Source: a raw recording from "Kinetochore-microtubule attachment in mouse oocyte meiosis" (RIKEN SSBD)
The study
The authors ask how the stability of kinetochore-microtubule attachments is regulated over time and space during meiosis I in mouse oocytes, considering Aurora B/C kinase, the phosphatase PP2A-B56, BubR1, Cdk1 and the stretching of bivalents.

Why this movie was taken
The set compares oocytes expressing mNeonGreen-Nsl1, PP2A-B56ε-mNeonGreen or PP2A-B56ε-mNeonGreen-Nsl1. Nsl1 is a kinetochore protein, so the double fusion is presumably meant to place the phosphatase at kinetochores. Which fusion this oocyte had is not recorded. Left panel: confocal fluorescence, maximum projection of 17 planes 1.5 µm apart; green is the fusion, magenta is H2B-mCherry (chromosomes). Right panel: transmitted light, middle plane only. 60 frames about 15.1 min apart, 0 to 891.3 min; one is missing and black. Field 30 µm, 0.068 µm per pixel. The stage at the first frame and any treatment are not recorded. Whole-field jumps are probably microscope re-centring. Images are smoothed, gamma 0.8, with fixed contrast per channel, so weak green may be mostly background; bleaching is uncorrected, and projection hides depth.

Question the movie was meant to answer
In an oocyte expressing one of these fusions, how do the chromosomes behave over time, and where and when is the green signal seen?

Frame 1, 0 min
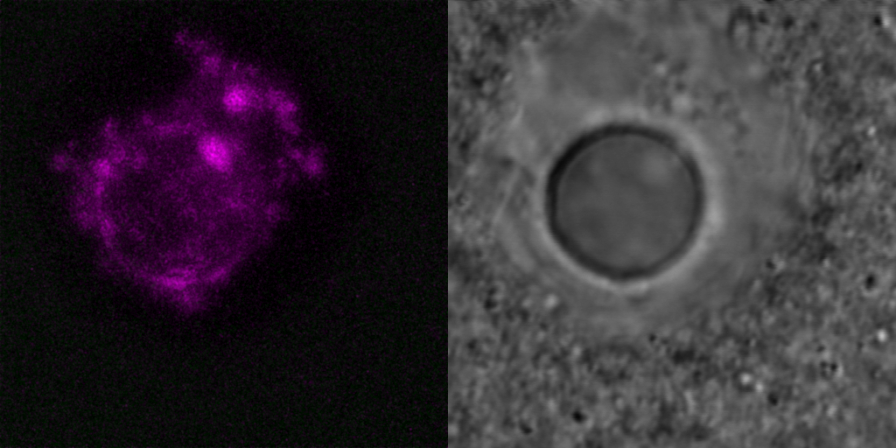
This is the nucleus of a mouse oocyte that has not yet built a spindle. In meiosis I, Cdk1 activation dissolves the nuclear envelope, 20 bivalents condense, and microtubules form a spindle around them. Kinetochores then capture microtubules. From other work, Aurora B/C destabilises these attachments, while PP2A-B56, recruited by BubR1, opposes it and lets attachments stabilise as bivalents stretch. The fusion expressed here, either kinetochore Nsl1, the phosphatase subunit, or both joined, tests where the protein sits and, if phosphatase is tethered, whether chromosome behaviour changes.

The oocyte is still at the germinal vesicle stage. A nucleolus about 10 µm across remains intact, and the diffuse fusion fills the cytoplasm but is kept out of a round zone about 20 µm across, so the nuclear envelope is still an effective barrier. H2B-mCherry marks chromatin wrapped around the nucleolus as a shell, with clumps and strands reaching into the nucleoplasm; the brightest clumps are probably pericentromeric heterochromatin. This surrounded-nucleolus arrangement is known from fully grown, transcriptionally quiet oocytes competent to mature. Individual bivalents cannot be resolved, so condensation is incomplete. The fusion shows no kinetochore foci, as expected if most of it has not yet reached the chromosomes.

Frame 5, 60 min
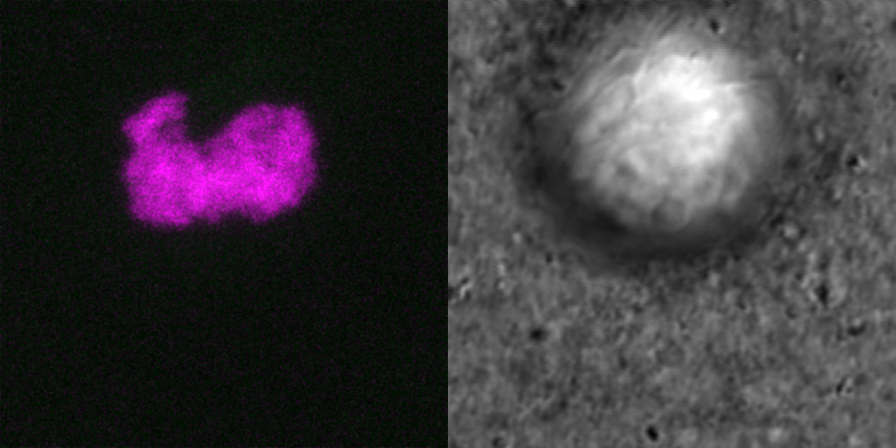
The oocyte has gone through germinal vesicle breakdown and entered meiosis I. The nucleolus and its chromatin shell persist until 30 minutes inside a nucleus whose outline is traceable at 15 and 30 minutes, and the diffuse fusion is still shut out of it at 15. At 30 minutes the fusion is weakly entering, at about half the cytoplasmic level; by 45 minutes it fills the former nuclear area more strongly than the surrounding cytoplasm. The barrier therefore fails around 30-45 minutes. At the same step the hollow shell becomes a ragged solid mass, about 13 by 9 µm at 60 minutes, down from roughly 18 µm across. Such an abrupt change fits Cdk1 activation, which disperses the nucleolus, dissolves the envelope and drives condensation. H2B-mCherry brightens, probably through compaction and perhaps added loading from the cytoplasm. Early microtubules, or actin, may be gathering the chromosomes, but neither is labelled.

Individual bivalents remain unresolved, and the fusion, though now enriched around the chromosomes, shows no kinetochore foci.

The refractile sphere arriving at 30 minutes coexists with the nucleolus, so it is a separate body, probably an injection oil droplet. It now overlies the chromosomes and hides any envelope remnants.

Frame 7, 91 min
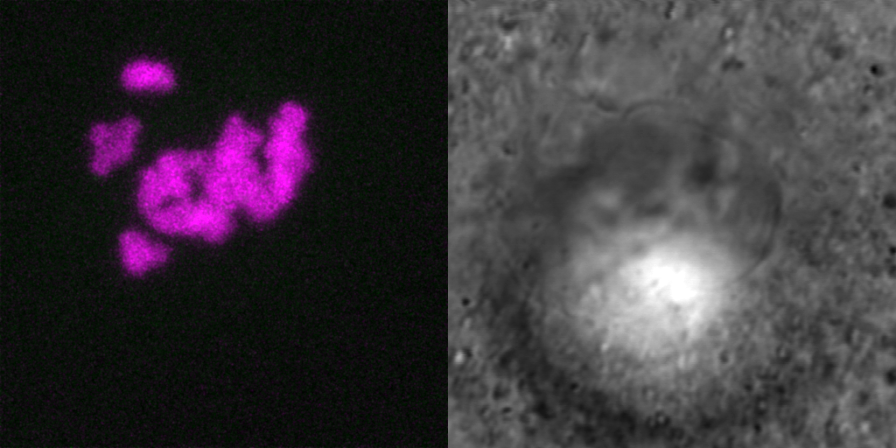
The oocyte is now in early prometaphase, and its bivalents are separating out of the condensed mass. At 76 minutes the H2B-mCherry chromatin is still joined in one irregular chain, with lobes budding from its ends. By 91 minutes three bodies about 3-4 µm across lie free on one side, each plausibly one or a few bivalents, and the rest has opened into thick strands with gaps. The chromosome set has spread from about 13 by 9 µm to nearly 15 by 15 µm, so the earlier gathering has reversed. Condensation can individualise chromosomes, but outward movement of several bodies suggests that forces, probably from newly assembling microtubules, are acting on them; neither microtubules nor poles are visible. Most bivalents still overlap, so they cannot be counted and orientation cannot be judged.

The diffuse fusion stays enriched around the chromosomes. A few faint spots, the clearest on the outermost isolated body, may be the first fusion at kinetochores, but they barely exceed noise.

With the refractile sphere displaced, a thin curved boundary appears beside the chromosomes. It may be residual envelope, though the edge of the droplet is equally possible.

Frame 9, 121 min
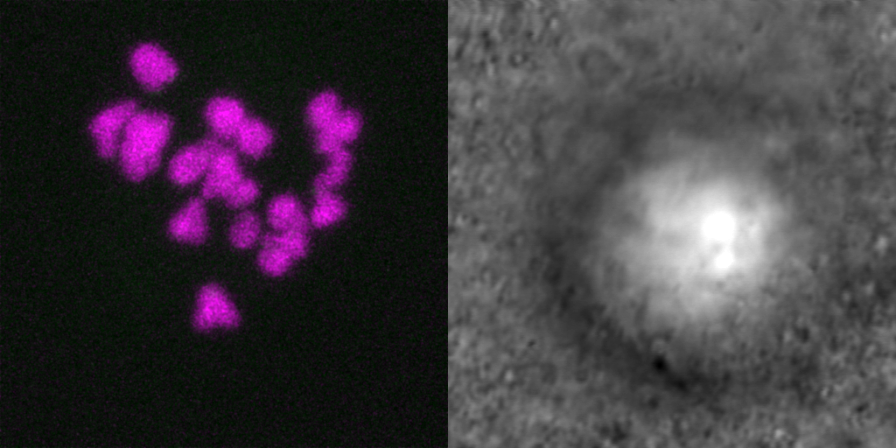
The bivalents have now largely individualised and moved apart, the expected course of prometaphase. By 106 minutes the H2B-mCherry mass has broken into a thick central column and smaller side groups; by 121 minutes the column has split into rounded or triangular bodies, mostly 2-3 µm across. Between 15 and 20 can be distinguished, approaching the expected 20, though overlap prevents an exact count. The set now spans about 18 by 19 µm, so separation comes with real dispersal.

In other mouse oocyte studies, microtubules assemble into a ball and push chromosomes to its surface before the spindle becomes bipolar. That is probably happening here, but microtubules are unlabelled, and this projection shows no clear belt or shared axis. Attachments cannot be judged from it.

The fusion is beginning to gather at kinetochores. About 20 faint spots lie on the bivalents by 106-121 minutes, where only one or two would be expected from noise, and none of the clearer ones lies off chromatin. The late, gradual start could reflect regulated recruitment of the phosphatase or simply slow build-up of the injected fusion.

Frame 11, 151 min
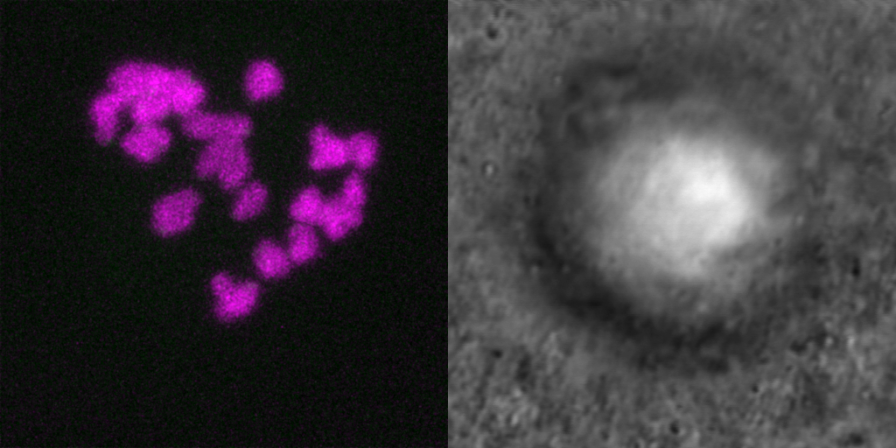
Prometaphase continues, and the bivalents are now being rearranged rather than spread further: the set still spans about 18-19 µm. On one flank, a compact cluster of three loosens and joins neighbours to make a curved chain. Opposite it, a formerly isolated body has merged with others into a thick group. One bivalent leaves its partner and ends near the edge, about 3-4 µm away after 30 minutes. These differing paths argue against simple drift and fit individual bivalents being carried outward by microtubules.

Several central bodies appear dimmer in H2B-mCherry, probably because they lie deeper. Bivalents on the near or far surface of a microtubule ball would project to the centre like this, so the arrangement supports that model without proving it. The granule-poor zone now has a fuller rim roughly matching the chromosome territory, possibly organelle exclusion by the forming spindle, although the defocused droplet could produce it.

No bipolar axis or plate has formed. The fusion keeps accumulating at kinetochores: more than 30 weak foci now sit on the bivalents, often in pairs, still far dimmer than the chromatin.

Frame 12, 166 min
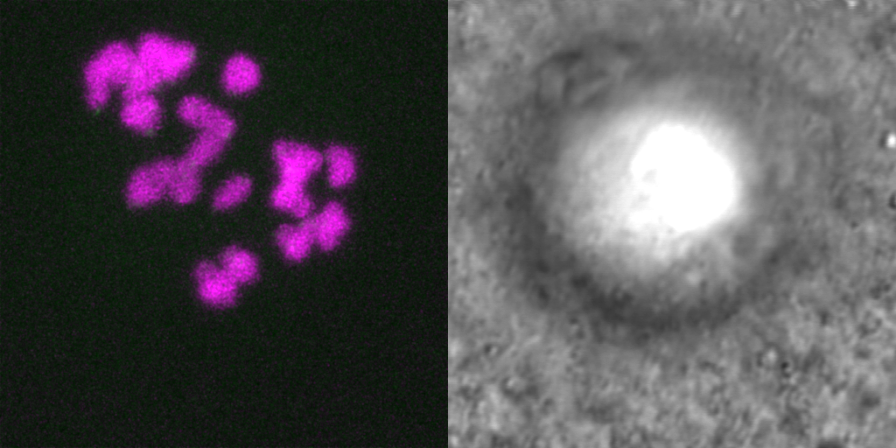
The oocyte remains in prometaphase, and its bivalents are changing neighbours within a territory of about 21 by 14.5 µm, already longer than wide. The curved chain on one flank breaks up: one bivalent moves next to the outermost body, while others draw together or pair behind the break. Opposite, the thick central group pulls away from the large cluster and extends into a zigzag that touches a previously separate bivalent. Relative to the shared shift of the whole set, these moves are about 1-2 µm in 15 minutes, while the lone bivalent beside the large cluster barely moves.

Such uneven, reversible associations suggest weak or short-lived microtubule contacts, probably lateral ones, as described in other early mouse oocytes. Overlap in projection could also make some contacts only apparent.

There is still no common bivalent axis or plate. The fusion is now clearly at kinetochores: about 40 small foci lie on the bivalents, the number expected from 20 bivalents with one co-oriented sister pair per homologue. Kinetochore recruitment therefore precedes any visible stretching or alignment.

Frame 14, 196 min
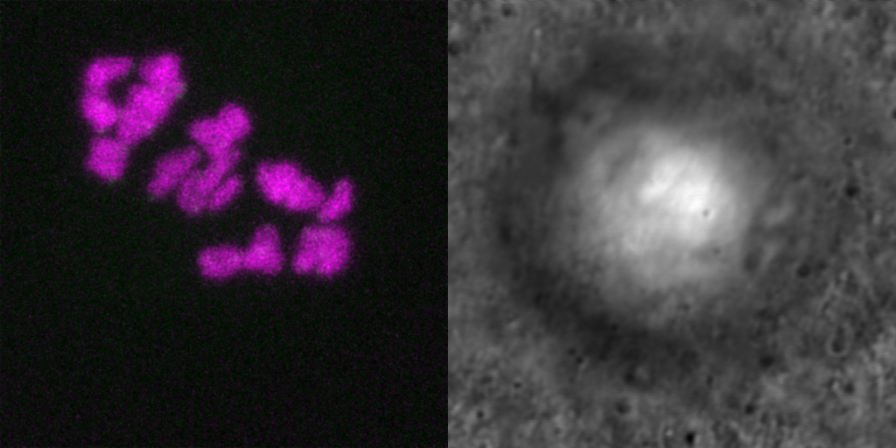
The bivalents remain in prometaphase, but their territory is becoming an elongated band, the first clear shared direction. It narrows from about 14 to 11 µm across, while its length stays around 21-22 µm. The lone bivalent that had barely moved joins the large cluster by 181 minutes, travelling about 3 µm, and by 196 minutes that cluster has opened around a central gap. At the opposite end, the separate pair turns and draws closer to its neighbours.

Several central bivalents now look elongated and lie roughly parallel, across the band. Because kinetochores pull bivalents lengthwise between poles, this could mean that a spindle axis is emerging across the band, with the band an early chromosome belt. Spindle elongation along the band, or a ball seen obliquely, remains possible; no tight plate exists.

The fusion's kinetochore foci number about 40 and grow slightly brighter, on compact and elongated bivalents alike, so its presence there does not depend on stretching.

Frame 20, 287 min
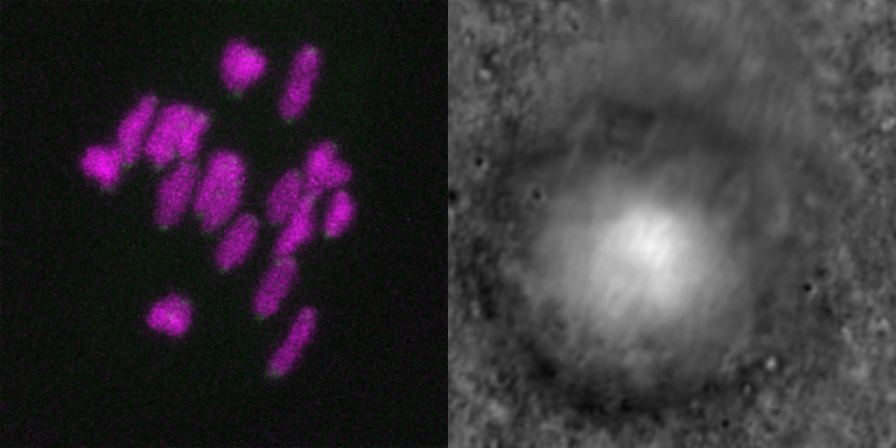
The bivalents are being pulled lengthwise along a shared axis, so the oocyte has probably built a bipolar spindle. At 211-227 minutes only a few central bivalents are parallel rods; from 242 minutes rods spread to the flanks, and by 287 most share roughly one direction. The longest reach 5-5.5 µm. Their axis runs across the former band, supporting the belt interpretation. Stretching suggests that homologous kinetochores face opposite poles under tension, although this does not establish that attachments are stable.

Alignment lags behind stretching: even some rods lie far from the main belt. One compact bivalent stays toward one presumed pole from 211 minutes, and another body lies off the opposite side at 287; they may be misoriented or viewed end-on.

The fusion's kinetochore foci have brightened steadily, and their positions now report orientation: isolated rods carry one focus at each tip, nearly 5 µm apart, as expected when homologues are drawn toward opposite poles. Nsl1 and B56 could both appear there, so this does not identify the fusion. Dim H2B-mCherry tracks elongation, even at the periphery, so stretching may explain the earlier dimness better than depth.

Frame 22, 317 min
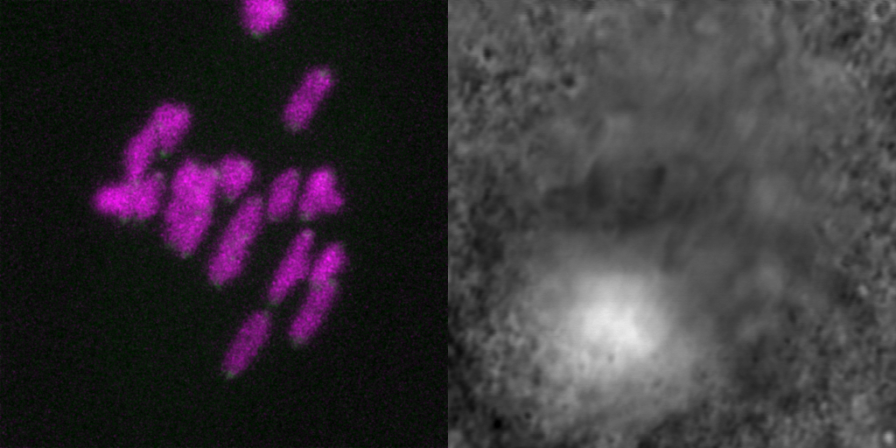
The bivalents off the belt now have opposite fates: one probably congresses while another is drawn poleward, and the stretched rods stay largely parallel, consistent with a lasting bipolar spindle. Relative to the belt, the compact body below it approaches by about 2 µm by 302 minutes, then is no longer separate at 317. It has probably joined the thick central group, where overlap hides it, though leaving the imaged depth is possible.

The compact bivalent on the other side recedes from the belt by roughly 5-6 µm over 30 minutes and now lies partly outside the field. Its travel means a net force toward that pole, but its visible fusion foci, about 2 µm apart, include one facing the belt. Both homologues' kinetochores are therefore not simply turned toward the near pole, and its attachment state stays open. The stretched rod near it keeps a nearly constant distance from the belt, so tension and alignment remain separable.

The fusion marks the tips of most rods, usually one focus per end, at about the same strength as 30 minutes earlier.

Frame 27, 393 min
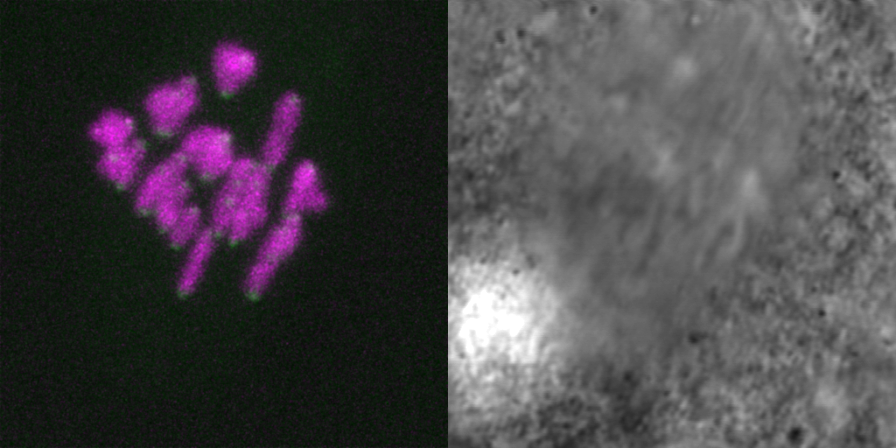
The spindle is now drawing off-axis bivalents back toward the chromosome belt, although no tight plate has formed. The outlying stretched rod reaches the belt's edge by 363 minutes, when rods lie parallel in two or three tiers. A second compact bivalent appears on the poleward side at 332 minutes. One of these closes from about 13 µm to 8 µm from the belt centre between 347 and 393 minutes. The other is last separate at 378, so overlap or loss from the imaged depth hides its fate.

The fusion keeps accumulating at the kinetochores and, more weakly, along whole bivalents, where its excess over the surroundings more than doubles from 317 minutes while H2B-mCherry barely changes. Nsl1 alone would not be expected to coat chromosome arms; in other cells PP2A-B56 also binds the chromosome scaffold RepoMan (PMC4703885). Each approaching compact bivalent carries one focus facing the belt and another away from it, about 2.5 µm apart along the spindle axis, against 5 µm or more in long rods. That fits bipolar orientation with little tension, or attachments still being corrected.

With the droplet displaced, streaks parallel to the rods cross the granule-poor zone. These may be spindle fibres, supporting bipolarity, though some could be bivalents themselves.

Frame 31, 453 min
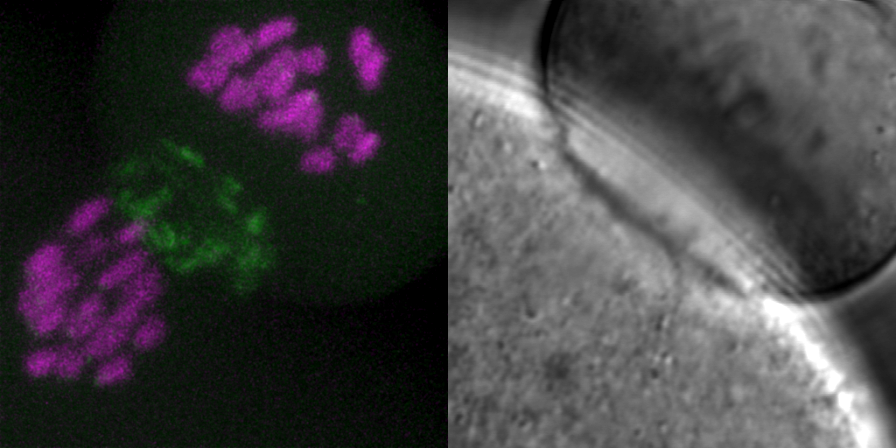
The oocyte has passed through anaphase I and is now dividing off its first polar body. By 423 minutes the bivalents form a tighter plate, but one compact bivalent, which had touched the group at 408, is apart again about 8-9 µm poleward, with a bright focus facing the plate and a second facing away. By 453 minutes two chromosome sets lie roughly 18-19 µm apart along the earlier rod axis, which strongly supports the bipolar spindle. APC/C activation and separase cleavage of arm cohesin would explain this; whether the stray bivalent aligned first was not captured.

Between the sets, where the polar body meets the oocyte, the fusion forms bright streaks about 11 µm across, probably on central-spindle microtubules at a furrow not yet closed. In other cells a KIF4A-PP2A-B56 complex acts there (PMC7108865), whereas Nsl1 stays at kinetochores, so the fusion probably contains the phosphatase. Kinetochore foci fall to about 40% of their 423-minute contrast but remain on both sets. That loss would suit B56ε without Nsl1; a double fusion is not excluded, because another oocyte of this set marks the midzone while keeping distinct kinetochore foci as its chromosomes separate.

No chromosome lags mid-spindle, but the polar-body set is scattered, and overlap prevents checking for equal segregation.

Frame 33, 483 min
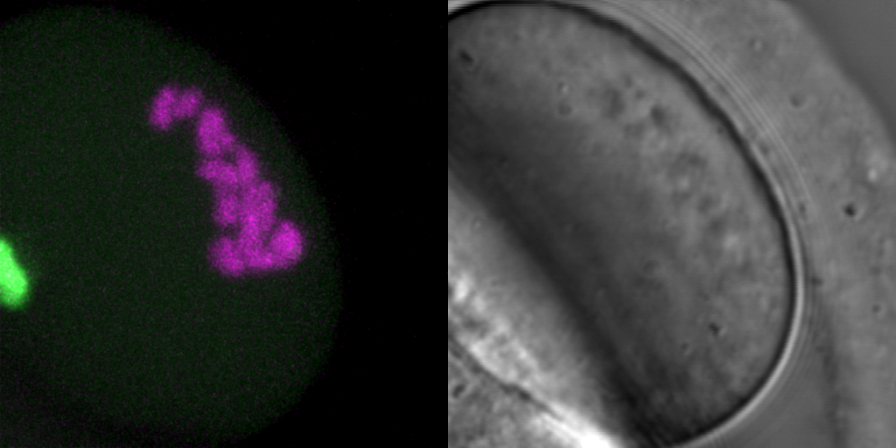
The oocyte is now squeezing its anaphase central spindle into a midbody, as the cytokinetic ring pinches off the first polar body. The fusion's loose streaks, about 11 µm across, become a single dense bundle some 6-7 µm long by 468 minutes. At 483 minutes it is still compact and bright, though partly outside the field. Actomyosin constriction probably gathers antiparallel microtubules together. The bundle is so much brighter that more fusion has probably joined, beyond compaction. This strengthens the case that the fusion carries PP2A-B56ε, which in other cells acts at the midzone; Nsl1 alone would not be expected to accumulate there, though Nsl1 joined to the phosphatase might.

The polar-body chromosomes move farther from the midzone, from about 11 to 13-14 to at least 16 µm, and gather into a band below the outer cortex. Spindle elongation and expansion of the polar body could both drive this. They remain condensed, and their kinetochore foci sink further, to a few spots barely above noise.

The oocyte's own set has left the field by 483 minutes, so its fate cannot be followed, and abscission cannot be judged.

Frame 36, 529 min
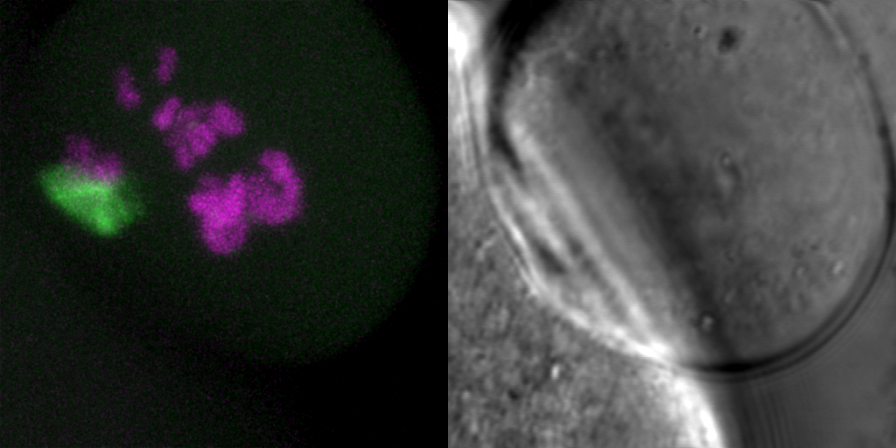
The polar-body half of the anaphase spindle is probably coming apart, leaving its chromosomes no longer held together. They keep their band at 499 minutes, but by 514 it has broken into an arc of clumps and strays, and the main clumps lie about 11 µm from the midbody. By 529 minutes that distance is 8-9 µm, reversing the earlier outward movement from at least 16 µm. A polar body tilting in depth would also shorten the projected distance. The clumps remain condensed, with no sign of nuclear reformation.

The midbody persists at the oocyte-polar body interface, but the fusion is spreading within it: the dense bundle is wedge-shaped by 514 and a dimmer, broader fan, about 7 by 4-5 µm, by 529. Its microtubules may be loosening and releasing the fusion, although tilt, depth or bleaching could contribute.

A faint chromosome group now overlaps the midbody. It may be a polar-body stray seen near the chromosomes at 514, or part of the oocyte's set. Layered boundaries suggest deep cleavage, but abscission remains unproven.

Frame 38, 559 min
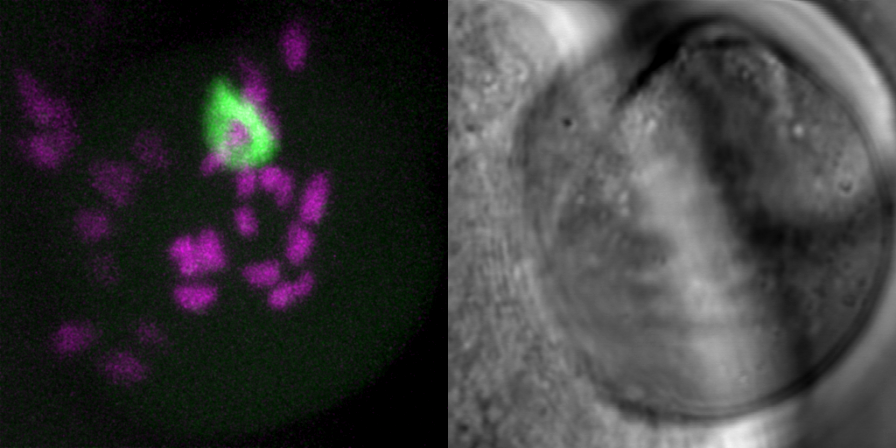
The polar-body chromosomes are dispersing as separate, still condensed units, presumably freed from the dismantled anaphase spindle. At 544 minutes a large clump abuts the midbody, with stragglers reaching about 10 µm away; by 559 minutes it has resolved into bodies about 2-3 µm long, plausibly homologues with paired sister chromatids, from beside the midbody to some 12 µm away. The pair's strong turn makes part of this approach and spread projection.

A second set re-enters on the granular oocyte's side at 544 minutes, probably the oocyte's own chromosomes, so the faint group at the midbody at 529 more likely belonged to the polar body. The dim, scattered arc at 559 may be this set lying deeper. Neither set decondenses, consistent with passing to meiosis II without interphase.

The fusion again marks a bright, sharp-edged midbody about 6 by 5 µm, now with a weaker centre, perhaps an oblique view of a hollow bundle. This weakens my earlier reading that it was loosening. Faint fusion foci also dot the polar-body chromosomes, and a few the oocyte's set, at about a third of their metaphase contrast, so some fusion remains at, or has returned to, kinetochores.

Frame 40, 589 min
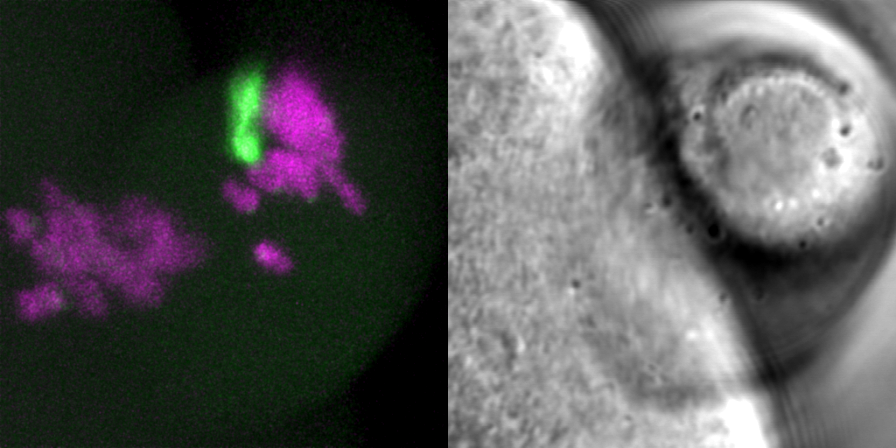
The oocyte's own chromosomes are gathering into a tighter, still condensed group, probably as meiosis II microtubules assemble around them. This set becomes clear on the granular side at 574 minutes, about 13 by 14 µm, and spans about 13 by 9 µm by 589. There is no plate or resolved spindle, and tilt could add to the narrowing. The fusion forms weak foci on both sets, over ten on the oocyte's chromosomes, at roughly a third of their metaphase contrast. Kinetochores are probably reloading it for meiosis II, although clearer focus could reveal foci that were already there.

Most polar-body chromosomes now crowd against the midbody, leaving one well apart at 589. They may be clustering, or pressed together by a granule-studded refractile sphere that overlaps them. Its identity is unclear: the droplet was last seen toward the oocyte's side of the spindle, so this may instead be part of the polar body. The strong turn also matters: a flat layer seen edge-on would look compact, so my dispersal reading at 559 may be overstated.

The fusion-marked midbody appears as a bar about 6.5 by 2 µm, lying across the line between the sets. With its earlier hollow face, this suggests a disc or ring seen edge-on. Its width has barely changed since 468 minutes, so further constriction is not evident.

